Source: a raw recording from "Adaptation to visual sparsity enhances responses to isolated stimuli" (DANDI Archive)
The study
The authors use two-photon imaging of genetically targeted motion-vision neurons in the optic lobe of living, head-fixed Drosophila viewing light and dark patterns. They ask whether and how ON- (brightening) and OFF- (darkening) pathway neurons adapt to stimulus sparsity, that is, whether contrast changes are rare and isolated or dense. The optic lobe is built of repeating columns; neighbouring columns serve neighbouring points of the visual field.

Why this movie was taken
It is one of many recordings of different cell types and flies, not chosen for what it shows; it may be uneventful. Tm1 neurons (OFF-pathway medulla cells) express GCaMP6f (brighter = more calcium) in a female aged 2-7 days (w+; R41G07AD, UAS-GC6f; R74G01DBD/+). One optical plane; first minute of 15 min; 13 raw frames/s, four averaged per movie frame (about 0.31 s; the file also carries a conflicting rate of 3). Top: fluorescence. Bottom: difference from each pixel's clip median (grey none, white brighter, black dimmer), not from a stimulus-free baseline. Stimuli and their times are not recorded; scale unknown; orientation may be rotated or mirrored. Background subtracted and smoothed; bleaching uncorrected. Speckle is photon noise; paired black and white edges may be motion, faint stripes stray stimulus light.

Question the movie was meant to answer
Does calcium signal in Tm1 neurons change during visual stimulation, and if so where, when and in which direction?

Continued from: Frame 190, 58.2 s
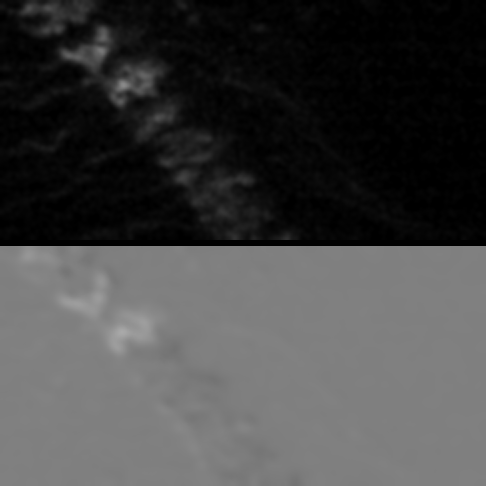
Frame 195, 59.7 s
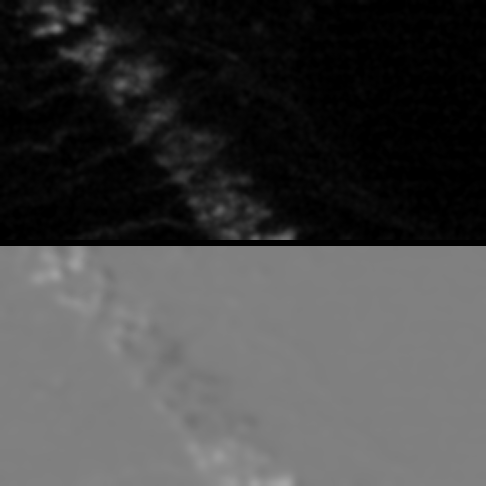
Excitation in the Tm1 row passes between neighbouring columns and then appears at both ends. The cluster on the narrow arbor's side peaks at 58.8 s, and the surging cell's cluster peaks at 59.1 s as that neighbour is already falling. So the pair raised together at 58.2 s keeps separate timing, fitting one input per column. A faint arcing process leaves the surging cell's cluster around its peak, weakly supporting this as its axon, though focus may contribute.

By 59.7 s both have lost most of their calcium. The outermost cluster is now raised, while the large end cluster, climbing since about 59.4 s, and the arbor beyond it are moderately raised with a faint incoming neurite. Mid-row arbors stay near or slightly below their median. Slight tissue movement adds edges but not these separate rises.

Peaks stepping toward the outermost cluster could reflect a moving dark edge, but the rise at the opposite end needs another input, so scattered local darkenings remain likelier. Without stimulus times, that is a guess.

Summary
Tm1 neurons relay OFF signals column by column. From other work, lamina cells, chiefly L2, excite them when light dims (PMC4496578), and they pass this to T5 in the lobula (PMC6338461). Neurites on both sides of the row, including a co-active pair on the surging arbor, make a medulla arbor layer likelier than lobula terminals.

Calcium was high in the outermost cluster at 0 s and cleared by about 1.2-1.5 s. Afterwards, single columns or small groups were excited repeatedly, usually clearing within about a second. Nine broad rises interrupted this, about every 6.1 s from 7.4 to 56.3 s. Excitation moved from the large end cluster toward the outermost one at 13.2-13.5, 25.2-25.5, 37.5-38.2 and 49.5-50.2 s, and the other way at 31.7-32.3, 43.7-44.0 and 55.7-56.9 s; the same reverse order was present but barely resolved at 7.4-7.7 and 19.1-19.7 s. One arbor, probably one cell, began to surge at 17.2 s, stayed very high to about 19.4 s, recovered by 21.2 s and responded again. Scattered responses continued to 59.7 s.

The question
Partly answered. Tm1 calcium clearly changes, mainly as brief increases in the arbors and their incoming neurites, followed by a return toward the clip median. Local rises show for example at 10.2, 22.8, 29.5, 41.8 and 58.8-59.1 s, broad ones at the nine times above, often doubling to quadrupling an arbor's resting signal. Dips below the median were slight and could be low activity or focus change, so inhibition is not shown. Column-specific timing and regularly reversing waves fit visual drive, but without stimulus times the movie cannot tie any response to darkening, firmly separate evoked from spontaneous activity, or test adaptation to sparsity.

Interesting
1. The nine broad rises came 5.9-6.4 s apart, and their direction along the row alternated every time, which random directions would do about once in 256. The simplest reading is a dark edge or bar sweeping back and forth, amid sparse local darkenings. I am confident of the rhythm and of seven directions, less of those at 7.4 and 19.4 s. The cause is inferred: tissue movement accompanies the rises and refocusing adds signal, though it cannot explain the reversing order. Two other Tm1 flies, filmed later in their recordings, showed no such clear rhythm, so it may belong to this stimulus or fly. Align stimulus logs and motion traces, and image a static calcium-insensitive marker.

2. One arbor surged for about two seconds while its neighbours stayed quiet, and its probable axon brightened with a lag. This suggests a self-ending calcium plateau or burst, with calcium accumulating in the axon. I am confident of the event, unsure of its cause. Search the full recording and other flies for repeats, vary laser power, and record voltage.

3. Three knots within one mid-row cluster rose and fell together, apart from the rest of it (7.4, 41.8-42.5, 48.3 s), and neighbouring clusters peaked in turn (58.8-59.1 s). The knots are probably one cell sharing a cluster with another; I am moderately sure. Sparse labelling and receptive-field mapping would test this.

